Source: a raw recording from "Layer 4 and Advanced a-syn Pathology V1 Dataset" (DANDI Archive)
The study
Mice received alpha-synuclein preformed fibrils, which seed Lewy-like aggregates, in primary visual cortex (V1). Neuronal calcium was then imaged in vivo, in layer 4 at 3-6 months after injection and in another mouse line at an advanced stage.

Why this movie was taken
It is one of many recordings collected to follow V1 activity; nobody chose it for what it shows. It is a spontaneous activity run in live Scnn1a-Cre:GCaMP8s mouse 1238, 5 months after injection; the file does not say whether this mouse got fibrils or was a control. Two-photon imaging of GCaMP8s, mainly in layer 4 excitatory neurons; it brightens when they fire and does not label aggregates. Left: fluorescence, fixed contrast. Right: the same field as dF/F against each pixel's 30th percentile in this clip, black 0% to white +66%; fine speckle is noise, embossed edges are tissue motion. The 150 frames cover 0 to 59.6 s, cut from a 3000-frame run at 10 Hz; each averages 4 raw frames (0.4 s), so faster events are blurred. Frames were rigidly aligned (largest shift 1 px), downsized and smoothed; bleaching was not corrected. Spatial scale not recorded; the view may be rotated or mirrored.

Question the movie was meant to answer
What spontaneous calcium activity, if any, do the labelled V1 neurons show, and where and when in the field?

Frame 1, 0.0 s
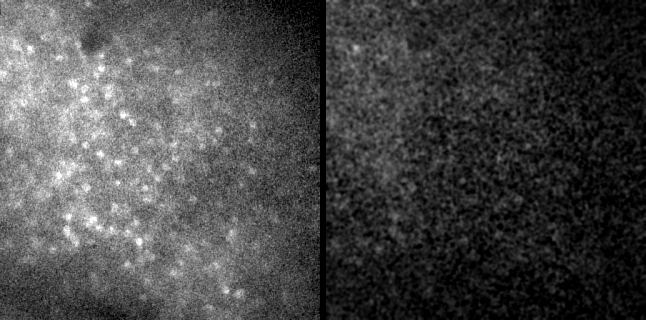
The labelled cells are mostly layer 4 excitatory neurons of V1, which receive visual input from the thalamus, excite one another and pass activity to layer 2/3. When a neuron fires, calcium enters through voltage-gated channels and binds GCaMP8s, so its soma brightens quickly and then fades as calcium is pumped out. With no stimulus in this run, any firing should come from ongoing thalamic and recurrent drive, which shifts with arousal. Alpha-synuclein aggregates could disturb that balance by impairing synapses, but this mouse's treatment is unknown.

Dozens of small somata stand out from a hazy neuropil of labelled dendrites and axons, most densely in the brighter half of the field; the dark gap among them is probably a blood vessel. Resting brightness alone does not show which cells are firing, because it also depends on expression and depth.

At this moment the network is mostly quiet at the level of single cells. One soma-sized spot near the vessel-side edge of the bright region rises clearly above its own baseline, probably a neuron that has just fired. The neuropil around it is also weakly raised, which could be shared low-level synaptic and axonal activity, though uncorrected bleaching would also make the first frame look brighter.

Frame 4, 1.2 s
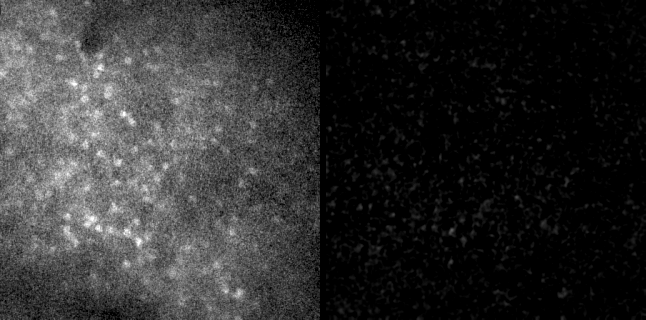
The network is settling into a quiet phase: the weak activity shared by the neuropil in the first frame fades within about a second, and no group of neurons fires to replace it. The haze of dendrites and axons drops steadily, and by 1.2 s almost the whole field is at or below its own baseline. The active soma in the bright region dims by 0.4 s and merges with the background by 0.8 s. That pace fits calcium being pumped out of the cytosol and released from GCaMP8s after a brief burst of firing.

Bleaching, suggested earlier, now looks unlikely, because it would not normally level off so fast. The shared fall probably means that common thalamic or recurrent drive has eased, though a small shift in focus could also dim the field. One of the paired somata beyond the main cluster stays faintly raised, too weakly to call firing.

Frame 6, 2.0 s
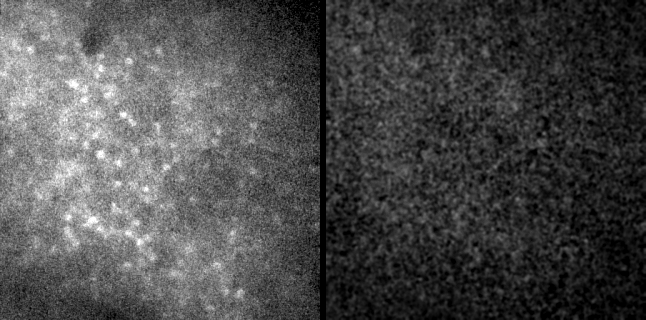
The quiet phase ends within a second as weak activity returns across the shared neuropil, without a clear burst in individual cells. The haze of dendrites and axons rises above baseline by 1.6 s, first and most clearly on the densely labelled side, and by 2.0 s the rise reaches most of the field, though it stays weaker along the edge beyond the chain of bright somata. Common thalamic or recurrent input, perhaps linked to arousal, probably drives many processes at once. The order could mean spread, but two time points and uneven labelling cannot establish a travelling wave.

The presumed vessel gap brightens by about the same fraction as the dense tissue beside it, roughly 15%. Out-of-focus neuropil light can fill such a gap, but an optical change would do the same, so the gap cannot tell the two apart; the uneven rise elsewhere is the better sign of calcium. The faintly raised paired soma is still visible at 1.6 s but merges into the background by 2.0 s. A thin arc on the sparsely labelled side could be a neurite or a motion edge.

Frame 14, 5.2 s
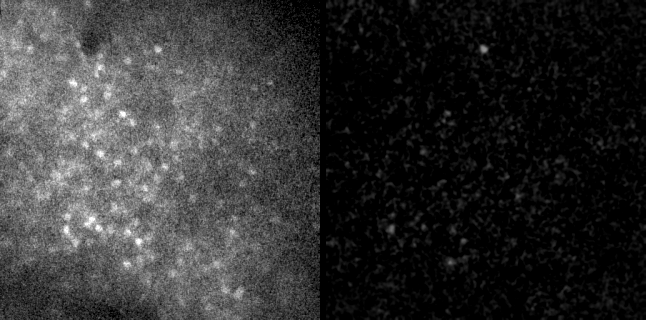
The network moves from one strongly active neuron to a brief, shared episode in which several neurons take part, then falls quiet again. The lone neuron, at the sparsely labelled margin level with the vessel gap, brightens by about 60% at 2.4 s, weakens relative to its surroundings, and rises again by 4.0 s to about 70% above its own baseline. Two peaks suggest repeated bursts rather than one slow decay.

The neuropil partly quiets at 2.4 s, then rises more strongly to about 16% by 3.2 s, most on the densely labelled side. Somata follow at 3.6–4.4 s: besides the lone neuron, at least six scattered cells stand out, clearest in two neurons at the edges of the lower cluster. Shared input probably arrives first and pushes only some cells to fire, although slower calcium build-up in somata could also produce this order. Weaker spots may reflect small changes in focus.

By 5.2 s the neuropil is back at baseline, with the lone neuron and a few others still raised, consistent with residual somatic calcium after the common drive eased.

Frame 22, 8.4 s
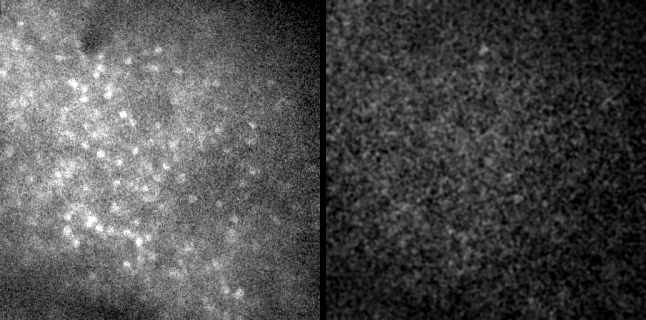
The network alternates between shared activity and quiet, and few individual neurons follow it. At 5.6 s almost all the neuropil is at or below baseline. It rises by 6.4 s, slightly more around the lower cluster, then through the middle and vessel-side regions by 6.8–7.2 s, and subsides by 8.0 s. This shifting pattern probably reflects changing thalamic and recurrent drive to different local groups, though focus and depth could shape it too.

One neuron in the central field brightens at 7.2 s and outlasts the neuropil at 8.0 s, so it probably fired during the shared input and then cleared its calcium. The lone marginal neuron stays raised throughout, fading only slowly; this long after its peaks, continued low-rate firing seems likelier than the residual calcium suggested earlier.

By 8.4 s a weak rise fills nearly the whole field, including sparsely labelled tissue, without a matching burst in somata. Shared input could cause this, but several somata change in sharpness, so a focus shift remains possible.

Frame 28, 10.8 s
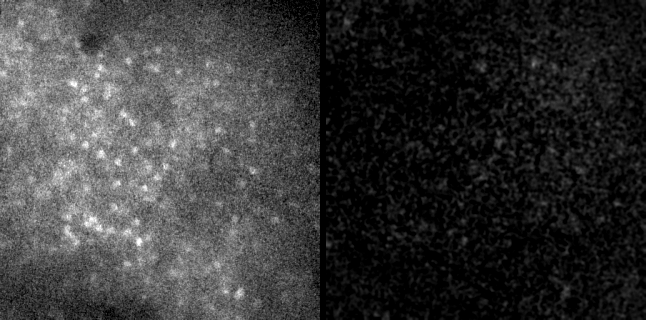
The network makes another quiet-to-active cycle, and this time a small local group takes part. The weak field-wide rise shrinks by 8.8 s, lowest in the tissue beyond the lower cluster. The neuropil then recovers slowly, first toward the vessel side, and peaks at 10.4 s, strongest in the moderately labelled tissue and the sparse margin. A central neuron there is faintly raised at 9.2 s and again at 10.0–10.4 s, while two neurons near the vessel-side margin also stand out at 10.4 s; one of these is already raised at 9.2–9.6 s. Shared input probably pushes these cells to fire as local drive builds.

By 10.8 s the dense region is back at baseline, while the two marginal neurons and nearby neuropil stay slightly raised. Activity there may clear more slowly. A drop this abrupt could have an optical part, but an uneven fall, lagging where the rise was strongest, fits calcium signals fading with shared drive. The earlier lone marginal neuron fades into the background by 10.4 s, so its prolonged firing has probably stopped.

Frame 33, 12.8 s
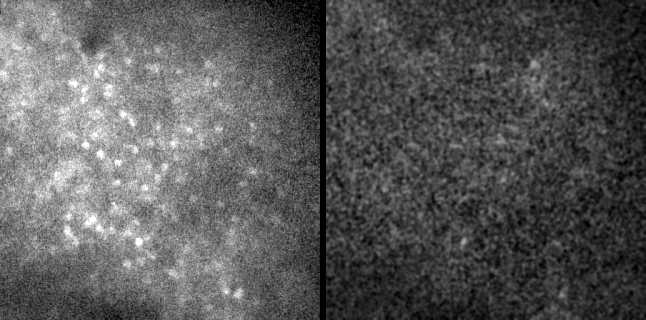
The network starts another active phase, built mostly from shared neuropil signal, with only a few neurons standing out. At 11.2 s most of the tissue is near baseline, with the middle and sparse margin only slightly higher. The neuropil recovers almost evenly at 11.6 s, rises across the field by 12.0 s, pauses at 12.4 s and climbs again at 12.8 s, to about 18–19% in the dense, middle and sparsely labelled tissue alike. Rising thalamic and recurrent drive probably depolarises many processes together. In layer 2/3 of mouse V1, neuropil signals are likewise coherent over at least 200 µm (PMC5519560). The dark tissue beyond the lower cluster rises less, but the vessel gap rises as much as its surroundings, so an optical contribution cannot be excluded.

The neuron at the end of the lower cluster is raised from 12.0 s and clearest at 12.4 s. The two neurons near the vessel-side margin stand out again at 12.4 s. Their repeated participation suggests that shared input readily recruits them, while most somata show no distinct burst.

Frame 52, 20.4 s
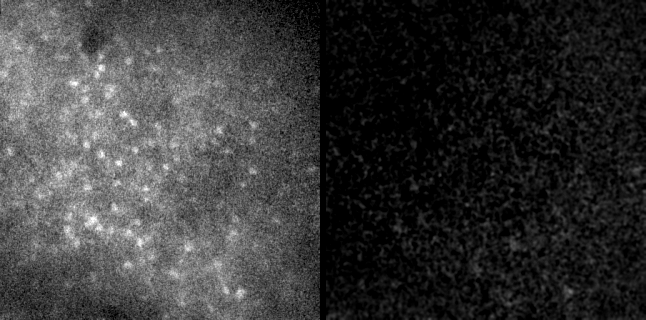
The network builds to its strongest shared event so far, and this time neurons across the field fire with it. The neuropil dips only slightly at 14.0 s, rises to about 20% by 15.2 s and peaks near 23% at 16.4 s, broadly across the dense, middle and sparsely labelled tissue and less around and beyond the lower cluster. A neuron in the lower cluster brightens first, clearest at 15.2 s. By 16.8 s about nine scattered somata stand out, in the dense region, the lower cluster and the sparse margin. Their spread suggests that broad input, rather than one local cluster, pushed the most excitable cells past threshold.

One marginal neuron responds most strongly, about 80% above its baseline at 16.8 s. It stays bright at 18.0 s, when most others have faded, and is faint by 19.2 s, suggesting a longer burst or continued firing. Another, between the lower cluster and the sparse margin, is raised from 15.6 s, fades at 17.6 s and is weakly raised again from 18.4 s, perhaps by further spikes.

The decline is stepwise, with a rebound at 19.2 s. By 20.4 s the dense region is at or just below baseline, while the sparse margin remains slightly raised, so the shared drive has probably waned unevenly.

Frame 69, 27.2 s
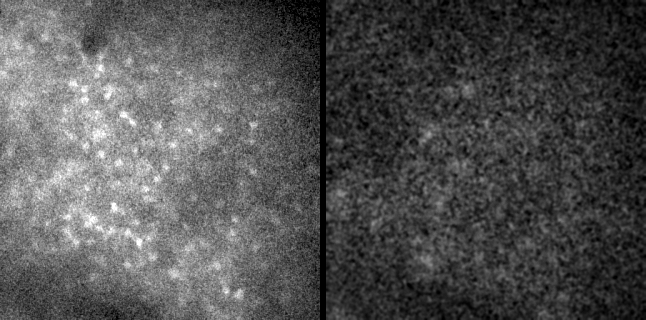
The network alternates between brief rebounds and lulls for several seconds, then enters another shared active phase. A small rise at 22.0 s, strongest on the dense side, gives way by 22.8 s to a lull about 9% below baseline in almost every region, including the sparse margin. The neuropil rebounds across the field by about 10% at 24.4 s and falls again by 25.2 s. Weakened and returning thalamic and recurrent drive may explain this, but swings so uniform across unevenly labelled tissue could also include an optical component.

One neuron in the moderately labelled central tissue stands out at 24.8 s, returns to the level of its surroundings at 25.2–25.6 s, and is raised again at 26.0–26.4 s. It probably fired two separate bursts as drive began to return.

By 27.2 s the neuropil rises across most of the field. One soma in the dense region brightens with it, and soft patches rise near the dense edge and beyond the lower cluster, perhaps local neuropil or out-of-focus neurons. Broad input has apparently returned, but it recruits few distinct cells, unlike the event at 16.8 s.

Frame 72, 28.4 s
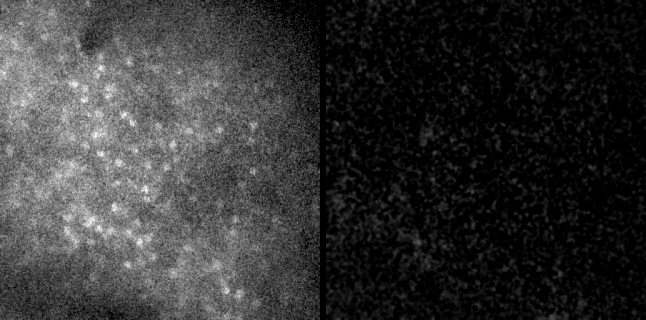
The shared active phase lasts about another second, then ends abruptly without recruiting a clear group of neurons. The neuropil stays weakly raised across the field through 28.0 s, which fits continued low-level thalamic and recurrent input. The soma in the dense region softens into a broader faint patch that outlasts the rest, so out-of-focus processes or a neighbouring cell may contribute to what looked like one neuron firing. The patch near the dense edge loses definition by 28.0 s, and the one beyond the lower cluster fades.

By 28.4 s nearly all tissue, including the sparse margin, drops by about 11% to its baseline within one 0.4 s frame. GCaMP8s could follow such a fall, since its half-decay in fly neurons is about 0.2 s (PMC10060165), so drive may simply have eased. The somata keep their positions and their relative brightness pattern, which argues against large movement or loss of focus. Yet the change is nearly the same fraction everywhere, so an optical component remains possible. Faint signal around the lower cluster and dense patch probably reflects residual activity.

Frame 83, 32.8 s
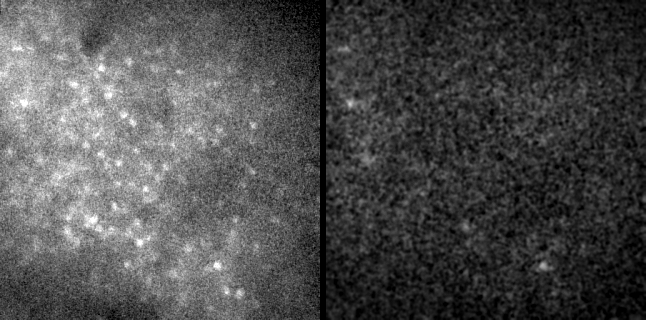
One neuron now fires largely on its own through a lull, before broad activity returns and a few other cells join it. The neuron, at the outer edge of the dense region opposite the sparse margin, rises from 30.8 s and is brightest at 32.0 s, about 28% above its surroundings, when most of the neuropil is at or below baseline. Its own recurrent or thalamic inputs, or high excitability, probably keep it firing without strong field-wide drive. A focus shift alone would not readily brighten this cell while dimming its neighbours. A second neuron near the outer edge beside the lower cluster flares only briefly, at 30.4–30.8 s.

The shared signal swings quickly: after a weak recovery at 29.2 s, nearly all the tissue dims by 30.0 s and returns by 30.4 s. The tissue barely moves during these swings, so drive or a uniform optical change is likelier than large brain movement.

By 32.8 s the neuropil rises across the field. A neuron near the paired somata brightens far more than the pair does, so it has probably fired. Fainter spots near the lower cluster and below the first neuron are less certain.

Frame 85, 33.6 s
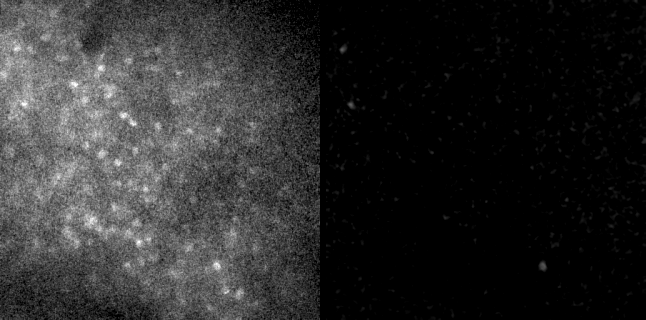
The shared active phase ends abruptly again, but a few neurons keep their calcium raised through it. The neuropil weakens at 33.2 s, mainly around the lower cluster and the tissue beyond it, and by 33.6 s nearly the whole field is about 7% below baseline. Drive may be easing. The somata keep their positions and the vessel gap does not darken relative to its surroundings, so large movement is not evident, but a uniform optical change could still contribute.

The neuron near the paired somata stays clearly raised at 33.6 s. Uniform dimming would hide such a signal, so this supports real firing, with calcium still clearing or further spikes adding to it. The neuron at the outer dense edge fades at 33.2 s yet remains faintly above baseline. Another soma nearer the corner also persists, although its changing outline leaves motion possible. The spot below them sharpens at 33.2 s and is gone by 33.6 s, while the one near the lower cluster fades earlier, so neither shows sustained firing.

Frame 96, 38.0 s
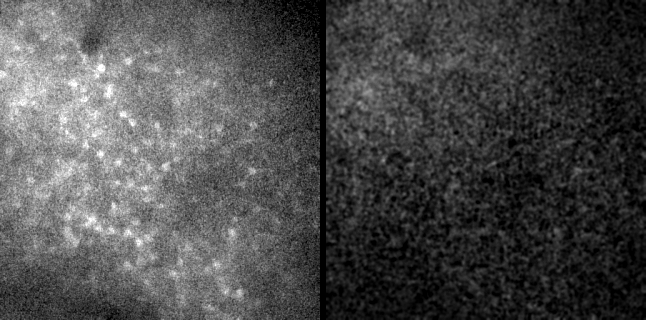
The last individually active neurons fall silent, and after two field-wide swings the network enters a strong shared phase that few cells visibly join. The neuron near the paired somata is only faint at 34.4 s and lost in the background by 35.2 s, which fits calcium clearing after its firing stopped. The outer dense-edge neuron fades by 34.4 s; the one nearer the corner lasts slightly longer and is faintly raised again at 36.0 s.

A weak rise fills the field at 35.6–36.0 s but collapses by 36.4 s, and almost all tissue reaches a trough about 13% below baseline at 36.8 s. So uniform a swing could include an optical component as well as reduced firing.

At 38.0 s the neuropil rises most in the dense region toward the vessel, by about 19% against 10% or less elsewhere, and the gap rises with it. This gradient favours local calcium activity driven by shared thalamic and recurrent input over a uniform optical change. The tissue shifts slightly in these frames, so the thin streak that appears centrally could be a neurite or a motion edge.

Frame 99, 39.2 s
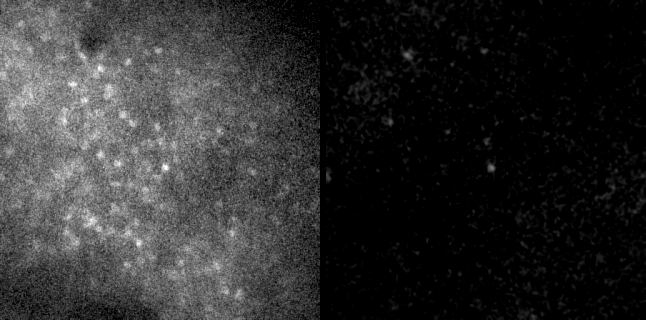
A small, scattered set of neurons now fires late in the shared phase. By 38.4 s three spots stand out: a soma in the central tissue, an elongated spot along the edge of the vessel gap, and a soma farther along the vessel-side margin. This last is the lone marginal neuron that fired from 2.4 s, now active again. All three stay raised at 38.8 s and, more faintly for the two near the vessel, at 39.2 s. An onset within one frame followed by slower fading fits a brief burst of spikes and then calcium clearance, probably as shared drive pushed the most excitable cells past threshold. The central neuron is the most convincing; the spot beside the vessel may be a process or a cell pressed against the vessel, and a small tissue shift in these frames may contribute. The streak seen at 38.0 s ends where the central neuron then brightens, so it could be that cell's own process or a motion edge.

The neuropil weakens unevenly, then falls abruptly by 39.2 s, least in the dense vessel-side region and the sparse margin. Drive may have eased, though an optical contribution remains possible. Neurons still visible against this dimming support real calcium signals.

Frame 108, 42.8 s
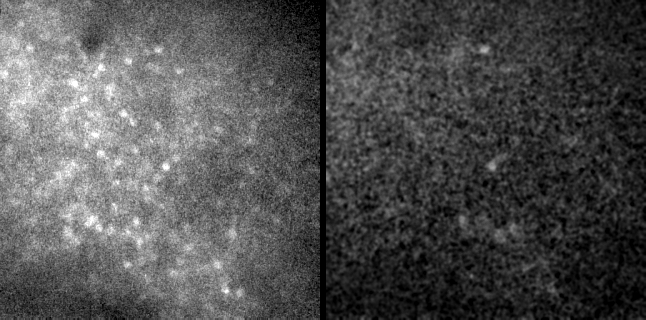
The network passes through another deep lull, then shared activity rebuilds over about two seconds and recruits some of the same neurons again. The central neuron stays about 20% brighter than its surroundings at 40.0 s although the whole field is then about 13% below baseline, and it fades by 41.2 s; the one along the vessel-side margin is weaker. This fits calcium clearing after their burst. Such uniform dimming, which includes the sparse margin, could still have an optical component.

The neuropil recovers first around and beyond the lower cluster at 40.8 s, spreads over the field at 41.2 s, slips back at 41.6 s, and climbs through 42.0–42.8 s, most on the dense side toward the vessel. This stepwise, uneven climb favours returning thalamic and recurrent drive over a single focus jump.

At 42.8 s both neurons brighten again, so shared input probably pushes these excitable cells past threshold first. A short streak joins the central soma, strengthening the idea that it is the cell's own process, though motion remains possible. Soft patches near the end of the lower cluster may be out-of-focus neurons. The spot beside the vessel does not return.

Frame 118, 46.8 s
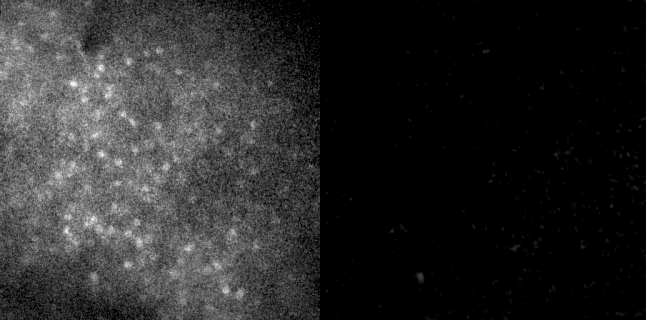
Several neurons fire in overlapping but separately timed bursts, showing that single-cell activity is partly independent of the shared signal. The central and vessel-side-margin neurons stay raised through 44.8 s although the neuropil dims sharply at 44.0 s, which fits further spikes or calcium still clearing. At the end of the lower cluster nearest the dense side, one neuron flares at 43.6 s and is faint by 44.8 s, a brief burst.

A neuron in the dark tissue beyond that cluster behaves differently: it rises from 43.6 s, peaks about 38% above its surroundings at 44.4 s, peaks again at 46.0 s and survives at 46.8 s. Two bursts or repeated firing probably sustain it, since focus alone would not readily hold it up through opposite field-wide swings.

At 45.6 s a soma beside the central neuron brightens where the earlier streak ended, so that streak may have been this neighbour rather than a process.

The neuropil peaks again at 46.0 s, then the whole field falls by about a quarter of its baseline brightness to 9% below it at 46.8 s. The somata keep their positions and pattern, so large movement is not evident; eased drive and a uniform optical change both remain possible.

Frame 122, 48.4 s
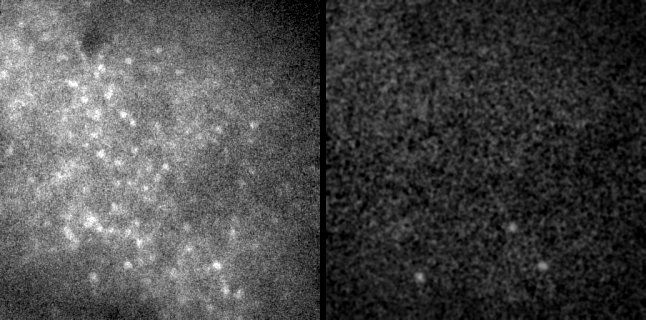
The network comes out of a deep lull, and three separate neurons stand out as shared activity returns. Nearly the whole field falls further by 47.2 s, partly recovers by 47.6 s, stalls at 48.0 s and rises clearly at 48.4 s, most on the dense side toward the vessel. That stepwise, uneven return fits renewed thalamic and recurrent drive, although an optical part cannot be excluded.

The neuron beyond the lower cluster stays visible through the lull and brightens again at 48.4 s, which suggests new spikes on top of calcium not yet cleared. The neuron next to the paired somata, the same cell that fired at 32.8 s, is slightly raised from 47.6 s and clear by 48.4 s, while the pair stays near baseline. Its second burst suggests that shared input readily recruits it. A third, between the lower cluster and the sparse margin, appears clearly only at 48.4 s. Each probably fired as shared input returned, but whether the third lasts is not yet known. Most of the dense-region somata show no distinct burst.

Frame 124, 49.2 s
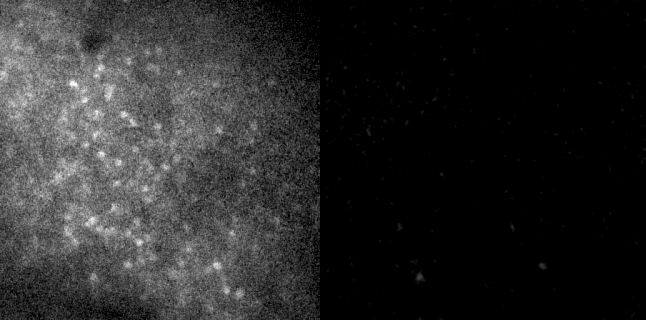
The shared active phase ends within 0.8 s, while two of the three active neurons keep their calcium raised. The neuropil falls first toward the sparse margin and in the middle by 48.8 s, lingering on the dense side toward the vessel, where it had been strongest. By 49.2 s nearly all the tissue is about 9% below baseline. The uneven start fits waning thalamic and recurrent drive; the final drop is nearly uniform, so an optical contribution remains possible, though the tissue shows no large movement.

The neurons beyond the lower cluster and next to the paired somata stay more than 20% brighter than nearby neuropil through this dimming, so their calcium is probably still clearing or being topped up by further spikes. The third neuron, between the lower cluster and the sparse margin, is faint at 48.8 s and almost gone by 49.2 s. It probably fired only a brief burst, although the general dimming exaggerates its fade. A faint spot in the lower cluster is too weak to call firing.

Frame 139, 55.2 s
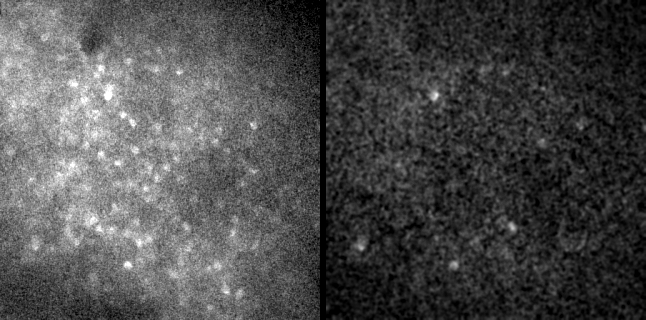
The network emerges from its deepest lull, and at the end several scattered neurons fire together. After a brief recovery at 50.0 s the field falls to about 16% below baseline at 50.8 s. The neurons beyond the lower cluster and next to the paired somata can still be distinguished from dimmed neuropil at 50.4 s and are lost by about 51.2 s, which fits calcium clearing.

The neuropil returns by 51.6 s, rises across the field at 53.2 s, and falls again at 54.0 s. During this weak phase one neuron toward the sparse margin lights up largely alone at 52.0–52.8 s and again at 54.0 s, so it probably fires on inputs of its own. At 55.2 s the neuropil rises again, and four other neurons stand out: one in the dense region below the vessel gap, one toward the outer edge beside the lower cluster (already raised at 54.8 s), one just beyond the lower cluster, and the one between that cluster and the sparse margin. This last cell also fired at 48.4 s, and the one just beyond the cluster at 4.0 s, so shared input probably recruits both readily. The sparse-margin neuron is faintly raised with them; the arc nearby may be a motion edge.

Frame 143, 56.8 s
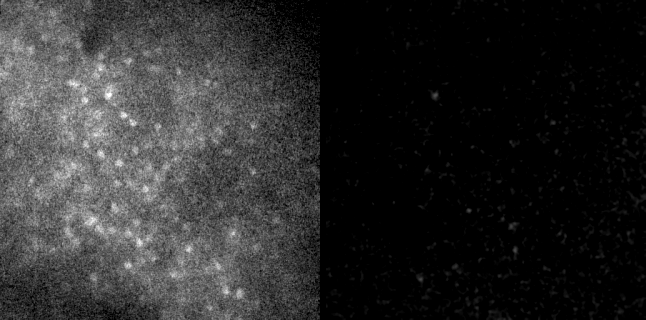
The small co-active group winds down one cell at a time rather than switching off together, before the whole field dims. The neuron just beyond the lower cluster is brightest at 55.6 s and fades through 56.4 s, while the one in the dense region below the vessel gap declines slowly and is still faintly raised at 56.8 s. The neuron at the outer edge beside the lower cluster stays visible until 56.4 s, and the sparse-margin neuron is raised once more at 55.6–56.0 s. These different time courses suggest that the cells fired different numbers of spikes after a common input, and then cleared their calcium. Two more neurons are clear by 56.0 s, and both have fired before: the one near the dense vessel-side corner at 0.0 s, and the one in the dark tissue beyond the lower cluster from 43.6 s.

The neuropil falls around and beyond the lower cluster by 56.0 s while the vessel side stays raised, which fits locally waning drive. The fall at 56.8 s is nearly uniform, so it may include an optical component. The arc is gone by 55.6 s, making a motion edge likelier than a neurite.

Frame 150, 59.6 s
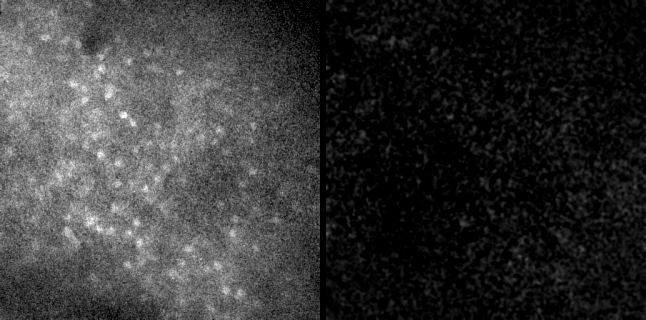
The network ends the clip with two more quiet-to-active swings, and only one neuron clearly outlasts the shared signal. This neuron, in the dense region below the vessel gap, remains raised at 57.2 s, weakens relative to its surroundings at 57.6 s, then brightens again to over 20% above them at 58.0–58.4 s, when nearly everything around it has fallen far below baseline. It is barely visible at 58.8 s and lost by 59.2 s. A second rise while the field dims suggests renewed spikes rather than slow clearance alone, though a focus shift that sharpens this soma could add to it.

The weak field-wide rise at 57.6 s is gone by 58.4 s, and at 59.2 s the field returns to slightly above baseline within 0.4 s of a deep lull, so optical changes may contribute to both. The last rise is stronger toward the vessel side, which leaves room for returning shared drive. By 59.6 s it fades in the dense and central tissue, with only faint spots near the vessel and in the lower cluster, too weak to call firing.

